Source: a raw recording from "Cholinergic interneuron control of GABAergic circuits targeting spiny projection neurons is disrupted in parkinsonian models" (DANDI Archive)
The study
The authors ask how striatal cholinergic interneurons, which release acetylcholine, influence GABAergic circuits targeting spiny projection neurons, comparing control mice with Parkinson's disease model mice.

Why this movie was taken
It is one of many repeated trials imaging electrically evoked acetylcholine release in several fields, slices and mice, and was not chosen for what it shows. This is a control male C57BL/6 mouse (mouse 1, slice 2, field 4, trial 2), in a live 280 µm sagittal slice. Two-photon imaging (920 nm) of GRAB-ACh3.0, a membrane sensor that brightens when it binds extracellular acetylcholine. Left: fluorescence, fixed contrast. Right: dF/F against the 3 s before the pulse, from -20% (black) to +150% (white). The field is a disc 50 µm across; black corners and central dot are unscanned. The clip has 240 frames over 12.28 s, about 51 ms apart. One electrical pulse is logged at 4.95 s, from a bipolar electrode outside the field. Frames are smoothed over three time points and in space, more strongly on the right; motion and bleaching are not corrected. Fine flicker is photon noise. No structures are labelled, and any drug in this trial is not stated.

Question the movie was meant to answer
Does the acetylcholine sensor signal change around a single electrical pulse in control striatum and, if so, when, where and for how long?

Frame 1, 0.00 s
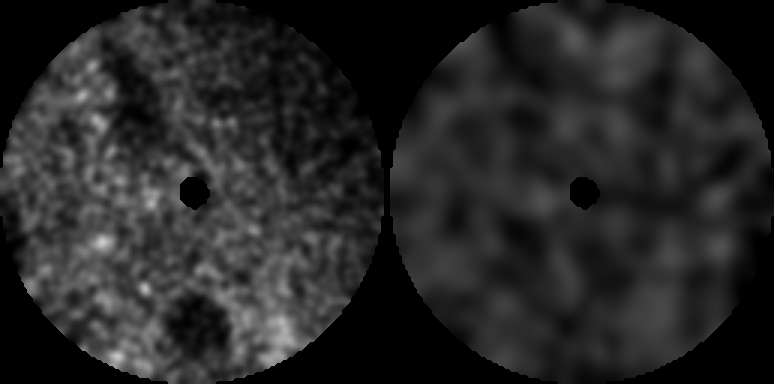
The striatal neuropil is at rest, about five seconds before the pulse, with only its ongoing acetylcholine level to report. Cholinergic interneurons are only a percent or two of striatal neurons, but their axons branch so densely that almost any 50 µm patch lies within reach of many release sites. In slices these cells often fire spontaneously. Acetylcholine acts on nicotinic receptors, including those on some GABAergic interneurons and dopamine axons, and on muscarinic receptors, until acetylcholinesterase breaks it down.

GRAB-ACh3.0, built on a muscarinic receptor, sits in the membrane and brightens as acetylcholine binds, so it reports transmitter outside cells rather than spiking. The single pulse will test how much acetylcholine these axons release, how widely it spreads and how quickly the signal recovers.

Sensor-bearing membrane forms a fine, grainy mesh, probably packed dendrites, axons and other thin processes. It surrounds a round gap roughly 8 µm wide, plausibly an unlabelled soma or a capillary in cross-section, and a dim elongated gap that could be a vessel or fibre bundle. One side is dimmer, suggesting less sensor there, not necessarily less acetylcholine. The dF/F stays near baseline, and its faint patches are within what photon noise could produce, so no release event can be identified.

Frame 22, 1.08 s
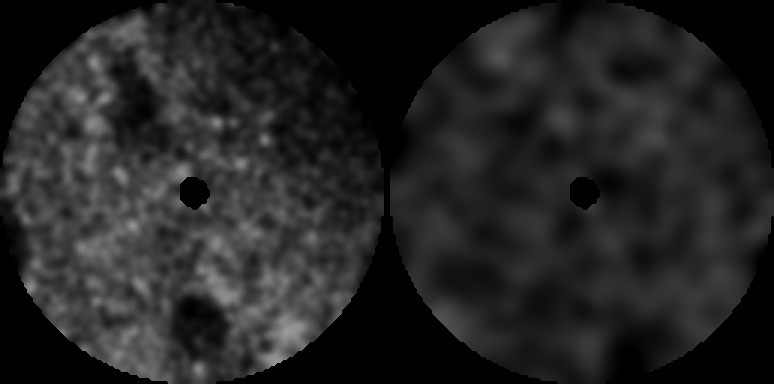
The cholinergic axons show no detectable synchronized release in this first second, but the sensor dims slowly across the whole patch. Average dF/F in the sensor-rich neuropil falls from about 7-10% above the later baseline to about 2%. Other trials of this study, in other mice, begin with the same slow fall, so bleaching at the start of scanning explains it better than a drop in acetylcholine. The small dF/F patches on top of it change place from one sampled moment to the next, and none persists or spreads as a local acetylcholine rise should.

This does not mean the cholinergic interneurons are silent. If they are firing spontaneously and out of step, as they often do in slices, scattered release balanced by acetylcholinesterase would give a steady level. That level would be part of the baseline fluorescence and therefore nearly invisible in dF/F. Small or very brief release events could also be lost in the noise.

The round gap and the elongated gap keep their places, so the tissue is stable enough for a later neuropil-wide rise to be read as sensor brightening rather than movement.

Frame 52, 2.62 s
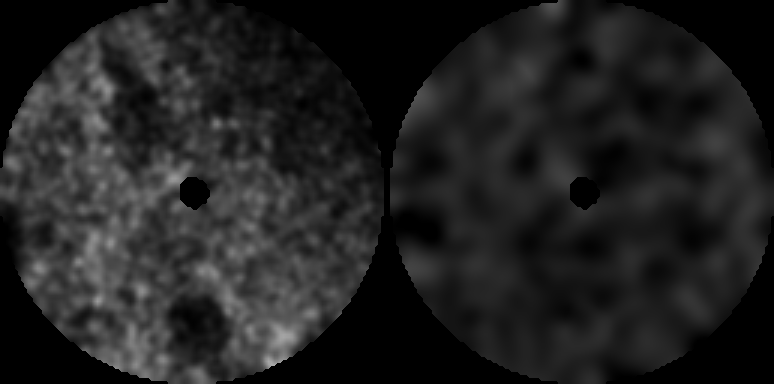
Extracellular acetylcholine stays near its resting level, with no detectable synchronized release by the cholinergic axons before the pulse. From about 1.95 s the recording is inside the 3 s baseline window, so an average dF/F near zero is partly built in. The early dimming of the sensor has nearly levelled off: the neuropil has lost only another 1-3% since 1.08 s. This gentle slope, shared with other trials, fits continuing bleaching, although a small fall in ambient acetylcholine could hide within it.

Patchy dF/F fluctuations are conspicuous on the sensor-poor side, where few photons and a small baseline exaggerate noise. They reshuffle within a quarter of a second rather than growing or fading in place, so they are not evidence of local release hot spots. Spontaneous release, if present, is probably too small, brief or evenly spread to stand out in a single trial. The two gaps hold their positions, so the tissue remains stable.

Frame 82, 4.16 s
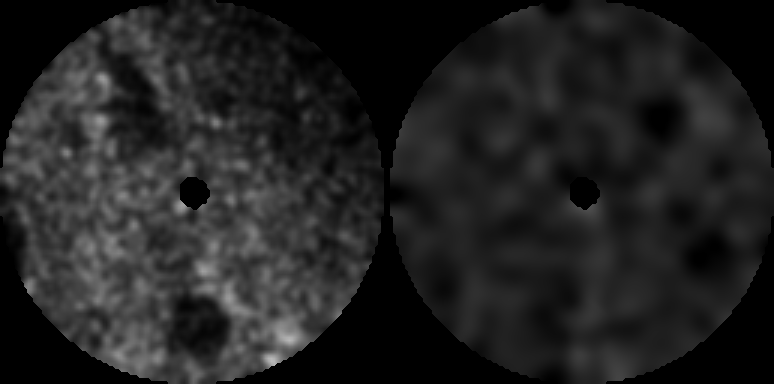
The cholinergic axons still show no detectable synchronized release, and acetylcholine across the patch holds near its resting level less than a second before the pulse. The neuropil has not visibly changed, and both gaps keep their places.

A fall in acetylcholine would also be informative: if the interneurons are firing tonically, a shared pause would let acetylcholinesterase clear transmitter and the sensor would dim. The darkest dF/F spots now, on and near the sensor-poor side, do not look like that. They are only a few micrometres wide and were absent a quarter of a second earlier, whereas overlapping axons pausing together should dim the neuropil broadly. Photon noise on a low baseline is the likelier cause.

Neither a burst nor a pause is therefore apparent, though small ones could be hidden. A prompt, neuropil-wide brightening after the pulse would stand out clearly from this background.

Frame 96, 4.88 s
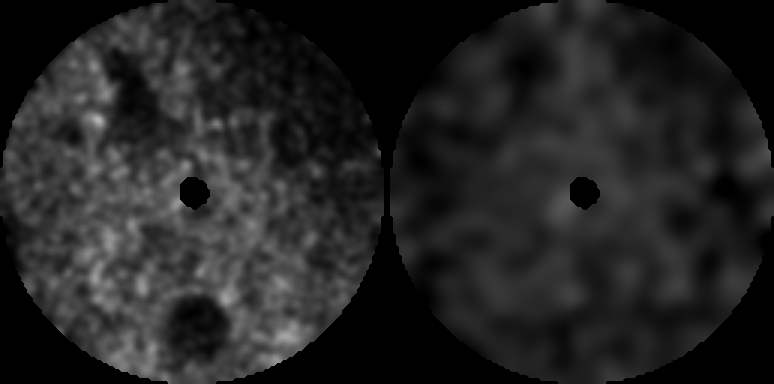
The cholinergic axons show no clear synchronized release up to the last moment before the pulse, so acetylcholine stays near its resting level. The small dark and light dF/F patches keep reshuffling, and those on the sensor-poor side at 4.16 s did not persist, supporting photon noise over a local pause in release. Both gaps hold their places.

In the current frame, about 70 ms before the logged pulse, the neuropil in the middle of the patch is faintly and more evenly raised. It is too weak and too brief so far to call release. If it grows, the three-point smoothing may have carried the first post-pulse signal slightly backward, so it should not be read as acetylcholine rising before stimulation.

The pulse will probably depolarize many cholinergic axons nearly together, directly or through their inputs. Synchronized release could then briefly outpace acetylcholinesterase and brighten the sensor across the neuropil.

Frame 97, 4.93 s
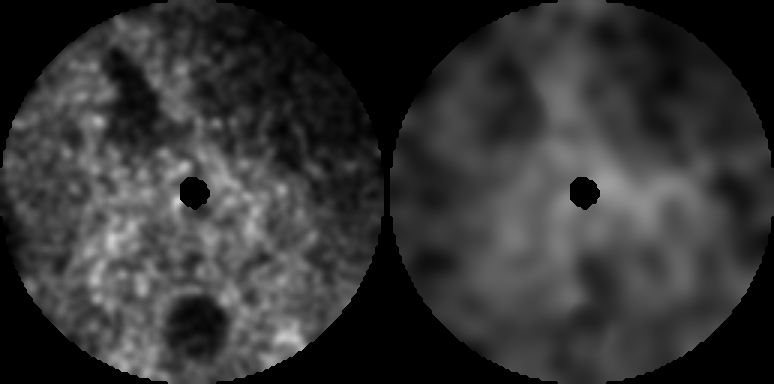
The cholinergic axons have probably begun to release acetylcholine together in response to the pulse, and the sensor is brightening across much of the patch. Within one frame, dF/F climbs from near baseline to very roughly 30-50% through the central neuropil, higher in places, and the raw fluorescence also brightens there. A joined rise this broad differs from the earlier reshuffling spots. It also makes the faint central rise at 4.88 s more likely to be the leading edge, carried backward by smoothing.

This frame is labelled about 20 ms before the pulse, but its scan time and smoothing can include later signal, so it does not show release before stimulation. Many axons are probably firing nearly at once, with calcium entry triggering release faster than acetylcholinesterase clears it.

The rise is weaker over the elongated gap and much of the sensor-poor side. Within the sensor-rich neuropil it weakens with distance from the centre of the scanned disc. The same gradient appears in other trials and mice, so it reflects the order in which the disc is scanned during the rise, not a central source of release.

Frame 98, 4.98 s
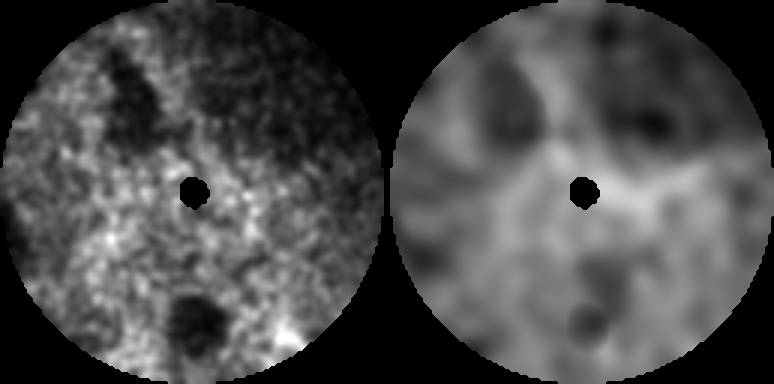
The pulse has clearly triggered release, and acetylcholine is now high through nearly all of the sensor-rich neuropil. In one frame, dF/F roughly doubles to about 60-80% in much of it, with the strongest band at very roughly 100-120%. Outer neuropil that lagged at 4.93 s has also risen, so the early central lead need not mean that release began there.

Such a broad rise fits many cholinergic release sites firing nearly together, with their transmitter merging in the extracellular space. Vesicle release itself probably lasts only milliseconds; the continuing climb probably includes slower sensor activation and the frame smoothing.

The round and elongated gaps stay in place and now stand out as weak responders, which argues against tissue movement or a uniform light artefact. Much of the sensor-poor side also lags, but with so little sensor there, low acetylcholine cannot be concluded. The brightest band borders that side and was already prominent, so it may mark denser release or more responsive membrane.

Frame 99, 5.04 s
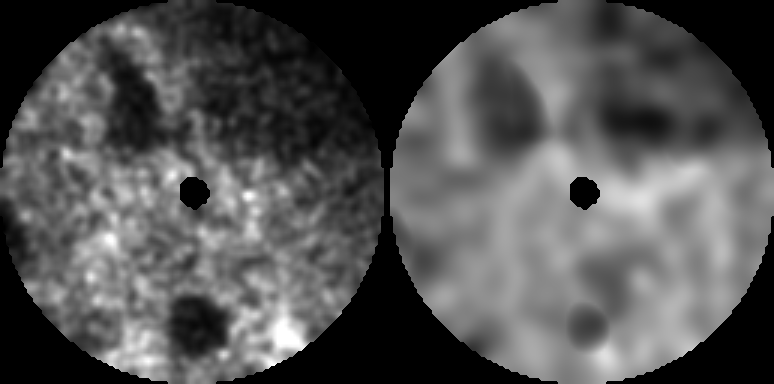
Acetylcholine release now seems to be near its peak effect. The sensor still brightens overall, but the gain is far smaller than in the previous frame, to very roughly 60-85% dF/F in much of the neuropil and about 115-120% in the strongest band. The slowing suggests that the synchronized release is mostly over, with sensor binding, continuing acetylcholinesterase clearance and frame smoothing shaping the top of the response.

The neuropil toward the rim of the patch gains most, while the middle has already levelled off and the strong band keeps its position. The response is filling in rather than travelling as a wave, as expected if many scattered release sites fired together and the rim was sampled later in its rise.

A patch beside the round gap contains plenty of sensor-bearing mesh yet reaches only about 40% dF/F. It may have fewer nearby release sites, or more sensor inside cells where acetylcholine cannot reach it; smoothing shared between these frames means its persistence needs later confirmation.

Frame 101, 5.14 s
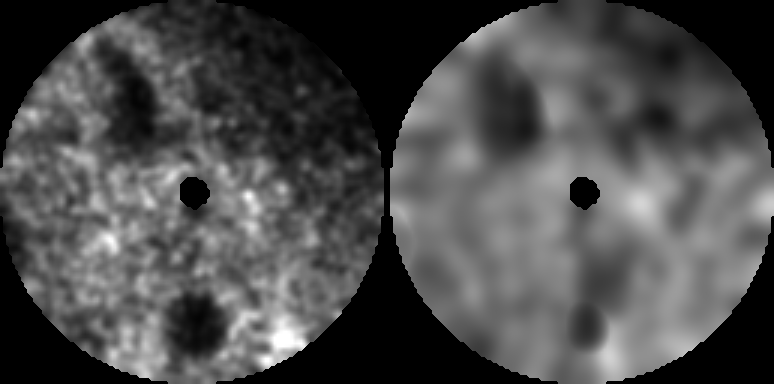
Acetylcholine's effect on the sensor has passed its peak and begun to decline, so clearance now probably outweighs any remaining release. The typical neuropil eases from roughly 75% to about 60% dF/F over two frames, and the raw mesh dims slightly. Bleaching cannot explain this, because the slow pre-pulse loss was only about 1% per second.

The fall is much slower than the rise. The sensor takes time to release acetylcholine, but in other control mice of this study it loses about 30% or more over a comparable 100 ms, against less than 20% here. Sensor unbinding alone is therefore unlikely to set this pace, and acetylcholine probably lingers or is still being released.

The strong band bordering the sensor-poor side fades along its outer arm, leaving a compact spot still above 100%. That spot may mark denser release or more responsive membrane, but one trial cannot separate these from noise. The weak patch beside the round gap persists, making a real local difference more likely, although the smoothing windows still share one frame.

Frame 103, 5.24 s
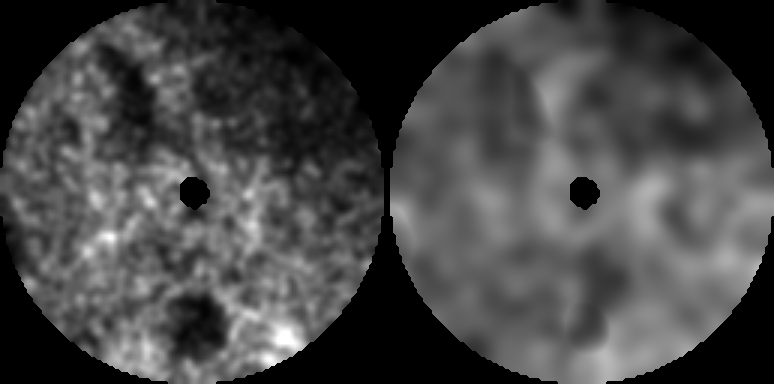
Acetylcholine's effect on the sensor keeps fading, as clearance and sensor unbinding outpace any remaining release. Much of the neuropil falls from about 60% to very roughly 45-50% dF/F in 100 ms, while staying well above its pre-pulse level. The decline is spread across the patch, with no second rise, as expected if one synchronized release is followed by recovery.

The middle and the area beside the sensor-poor side stay higher than the neuropil outside the elongated gap. Faster local clearance there is possible, but this short, noisy interval cannot establish it. The gap itself stands out less, partly because its surroundings have dimmed; its own small rise is probably noise on a low baseline rather than late release.

The compact spot, above 100% at 5.14 s, has softened into a broader arc near 80%, so its exact shape is unreliable even though this border region remains the strongest. The weak patch beside the round gap persists beyond the smoothing window of 5.04 s, which strengthens the case for a real local difference.

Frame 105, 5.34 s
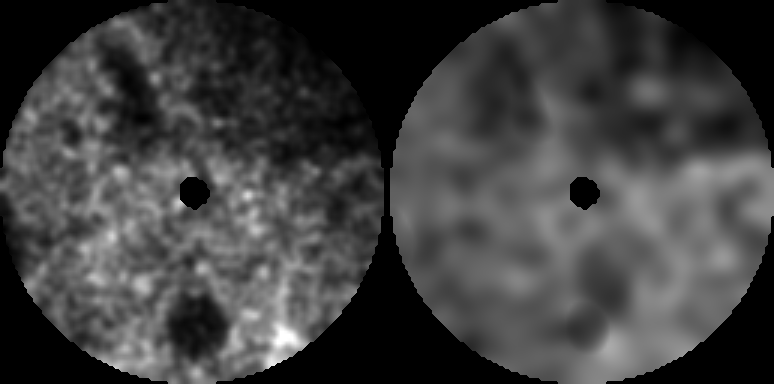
Acetylcholine's effect on the sensor continues to fade about 0.4 s after the pulse, but more slowly than in the previous interval. Much of the neuropil eases from about 50% to very roughly 40-45% dF/F and keeps more than half of its peak. By this time in other control mice of this study the same sensor has lost more than three quarters of its peak. Unbinding alone can therefore be faster than this, so acetylcholine itself probably stays raised here, through slow clearance or continued unsynchronized release. Blocking acetylcholinesterase in striatal slices lengthens this sensor's signal in a similar way [PMC13449880], but whether a drug was present here is not stated.

The sensor-rich neuropil along the sensor-poor side is still strongest, at about 60-75%. Its bright arc breaks up and shifts, so the regional difference looks more reliable than any single hot spot. Much of the sensor-poor side is now near baseline, with a few changing spots that noise could explain. Background light there could also dilute dF/F, so faster clearance cannot be inferred. The weak patch beside the round gap persists, further supporting a local difference.

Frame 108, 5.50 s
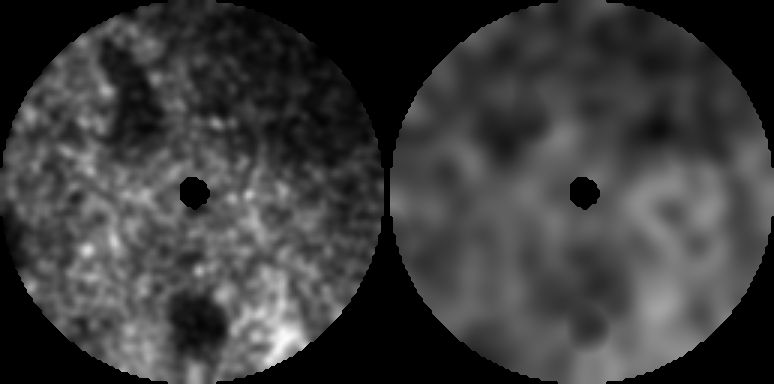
Acetylcholine's effect on the sensor is still fading about 0.55 s after the pulse, now slowly. The typical neuropil slips from roughly 43% to 37% dF/F, only now halving its peak, with no patch-wide second rise to suggest another synchronized release. In other control mice of this study the sensor halves in about 0.2 s, so the long tail probably carries lingering acetylcholine or continued scattered release as well as sensor unbinding.

The strong band bordering the sensor-poor side fades after 5.39 s, and a ring-like pattern near 60% is left in the neighbouring neuropil. The fine shape of its rim changes from frame to frame, as noise would. Its dim centre, only 2-3 µm wide, is steadier: the same spot has lagged its surroundings by roughly 15-25 percentage points since the peak, although its baseline fluorescence is normal. It may be a process with little surface sensor or few nearby release sites. The weak patch beside the round gap also persists.

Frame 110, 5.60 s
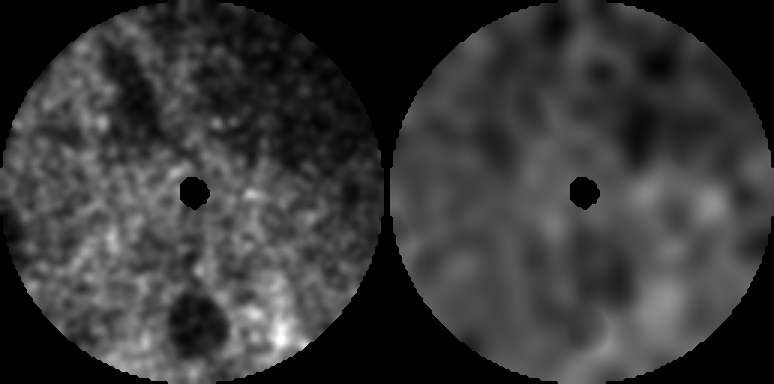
Acetylcholine's effect on the sensor is still draining away about 0.65 s after the pulse. The typical neuropil falls from about 37% to 30% dF/F in 100 ms, a steady rather than stalling decline, and the brightest raw mesh dims a little. With no broad rebound, nothing suggests a second synchronized release, but a small or desynchronized one could be hidden. Continued scattered release would be hard to tell from slow clearance in this tail.

The rim of the ring-like pattern breaks into separate spots, so its shape was probably noise, but its dim centre is still faintly visible. A broader patch in the sensor-rich mesh on one side of the round gap holds near 55-60%. Its high baseline makes it less noise-prone, and dF/F partly corrects for sensor amount, so stronger release or slower recovery there is possible, though the smoothing windows still overlap. The weak patch beside the gap also persists near 10%, while much of the sensor-poor side lies near baseline with shifting dark spots that fit noise.

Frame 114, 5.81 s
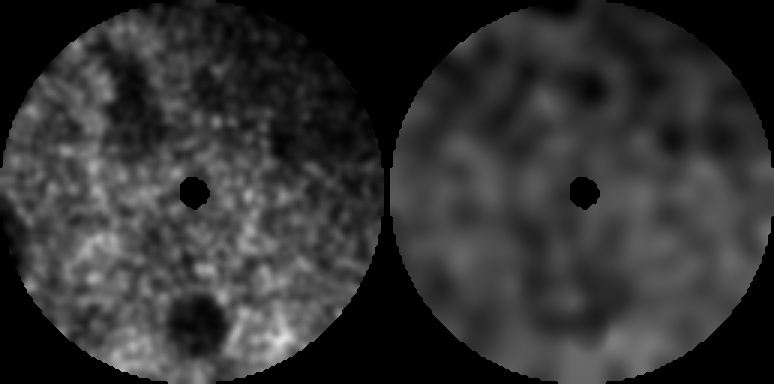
Acetylcholine's effect on the sensor keeps fading about 0.85 s after the pulse. The typical sensor-rich neuropil slips from about 30% to 24% dF/F, still well above rest and with no broad rebound. In other control mice of this study the sensor is almost back to baseline by now, so this tail probably reports acetylcholine still present or still being released, with sensor unbinding adding to it.

The stronger mesh beside the round gap falls from near 55-60% to about 35-40%, and the bright spots bordering the sensor-poor side fade too. Both still exceed the typical neuropil, so their lead has shrunk in size without disappearing. The weak patch on the gap's other flank remains under 10%, below its surroundings, so it has not caught up either.

Dark spots near the elongated gap and in the sensor-poor side overlie little sensor, so noise explains them better than a local acetylcholine dip.

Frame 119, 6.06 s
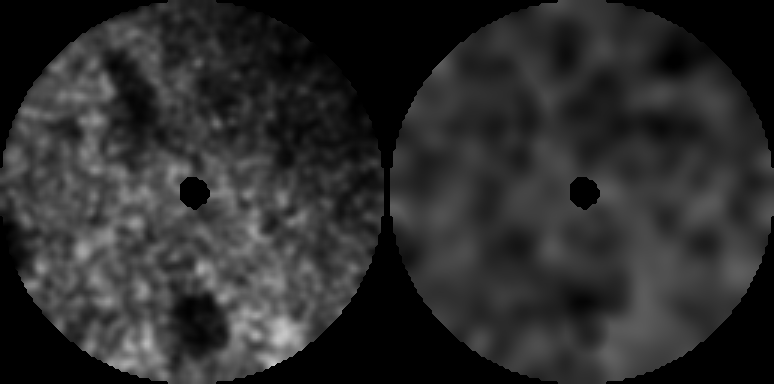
Acetylcholine's effect on the sensor is well on the way to rest about 1.1 s after the pulse, with no patch-wide rebound to indicate another synchronized release. The typical sensor-rich neuropil eases from about 24% to 15% dF/F over 250 ms. Its pace is steady and still slower than the sensor shows in other control mice, so a little lingering acetylcholine or continued scattered release probably contributes alongside the last bound sensor letting go.

The sensor-rich mesh beside the round gap still holds near 30%, about twice its neighbours. Its excess has outlasted the smoothing, making a stronger response or slower recovery there plausible. The weak patch bordering the gap lies near baseline, consistent with a lasting local difference in a place where sensor is plentiful.

Small bright spots near the elongated gap appear and fade within a few frames, as noise would. Both gaps keep their position and contrast, so tissue movement does not explain these local differences.

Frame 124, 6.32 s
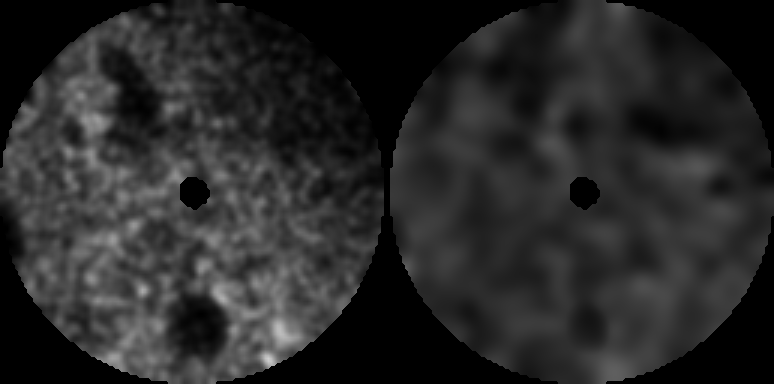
Acetylcholine's effect on the sensor is now close to rest about 1.4 s after the pulse. Much of the sensor-rich neuropil eases from about 15% to very roughly 10% dF/F, with no broad rebound to suggest another synchronized release. So small a remainder could be the last sensor unbinding, a trace of lingering acetylcholine or a little spontaneous release.

The stronger mesh beside the round gap falls from near 30% to about 15-20%, still somewhat above its neighbours. The weak patch on the gap's other flank blends in with its dimming surroundings. Both fit differences mainly in response size, though slower recovery in the stronger mesh remains possible.

A small bright patch bordering the sensor-poor side outlasts the smoothing but shifts and changes shape. Noise on a low baseline is likelier than late local release. Neither gap has moved, so tissue displacement is not behind these differences.

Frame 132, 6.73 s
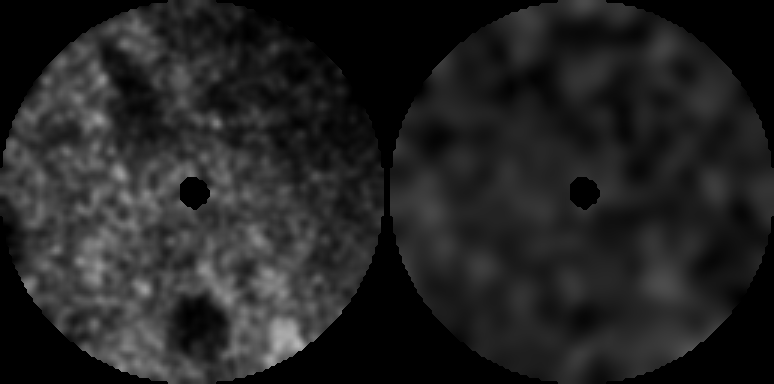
Acetylcholine's effect on the sensor has almost returned to rest about 1.8 s after the pulse. Much of the sensor-rich neuropil eases from about 10% to very roughly 3-5% dF/F over 400 ms, with no patch-wide rebound to suggest another synchronized release. A remainder this small is hard to separate from photon noise, so the last sensor unbinding, slight spontaneous release and baseline drift can no longer be told apart.

The bright patch bordering the sensor-poor side has dispersed into spots that reshuffle within a few frames, supporting noise over late local release. The stronger mesh beside the round gap averages near 15%, where it has stayed since 6.32 s while its neighbours fell by more than half. Its individual bright spots change shape, but as a whole it is the last part of the patch to recover. Slower clearance, continued release or a larger initial response could each explain that.

Both gaps keep their position and contrast, so a focus shift is not needed to explain the difference.

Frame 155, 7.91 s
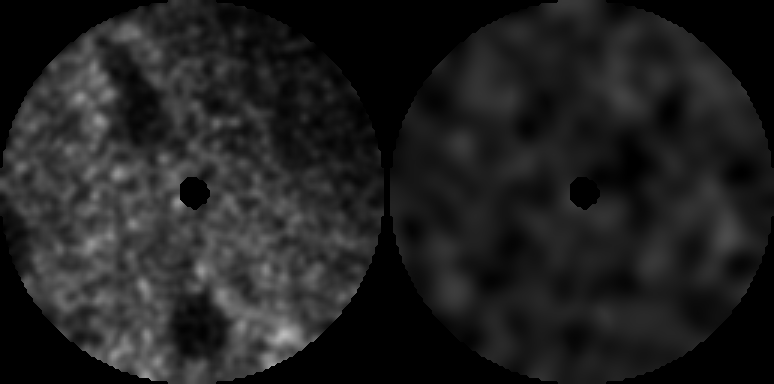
Extracellular acetylcholine is back near its resting level about 3 s after the pulse, as far as this sensor can tell. Most of the neuropil lies within a few percent of its pre-pulse dF/F, and the remaining light and dark patches reshuffle as they did before stimulation. The sensor therefore recovered mostly within about 2 s, and no second synchronized release followed.

The axons also show no broad dip below baseline beyond a 1-2% loss that continues the slow pre-pulse dimming. If the interneurons fire tonically, a shared pause after the pulse could have lowered acetylcholine, but a brief pause may have been masked by the slow decay, and a small one by noise.

The stronger mesh beside the round gap was the last to recover, staying slightly above its neighbours until about 7.1-7.4 s; by now it matches them. Its slower return was therefore temporary, with no lasting local rise in acetylcholine.

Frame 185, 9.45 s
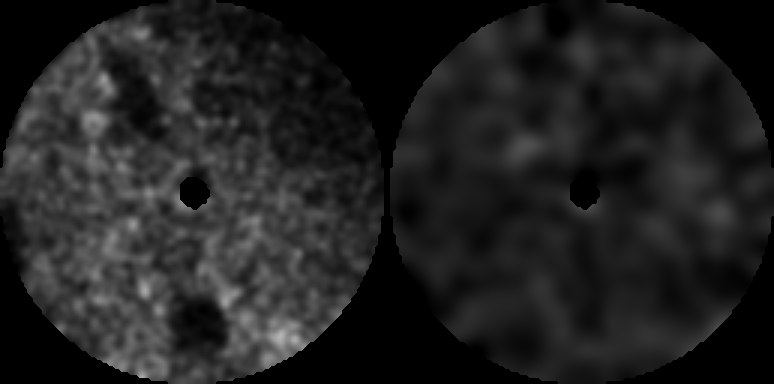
The cholinergic axons show no further synchronized release, and acetylcholine stays near its resting level through about 4.5 s after the pulse. Most of the neuropil remains within a few percent of its pre-pulse dF/F, with neither a broad rise nor a marked dip. The faint patches near the sensor-poor side and beyond the inner end of the elongated gap change place between sampled moments about 250 ms apart, as photon noise would, so they do not mark local release.

The average sits about 2% below the pre-pulse level, on the same gentle slope as before the pulse, so slow bleaching accounts for it. The pulse therefore caused no large, lasting change in ambient acetylcholine, although one of a percent or two would be hidden by that slope. Whether the axons could release as much again is a separate matter. In other striatal slices, single interneurons driven every 5 s released acetylcholine reliably each time [PMC10611775], but only a second pulse would test that here.

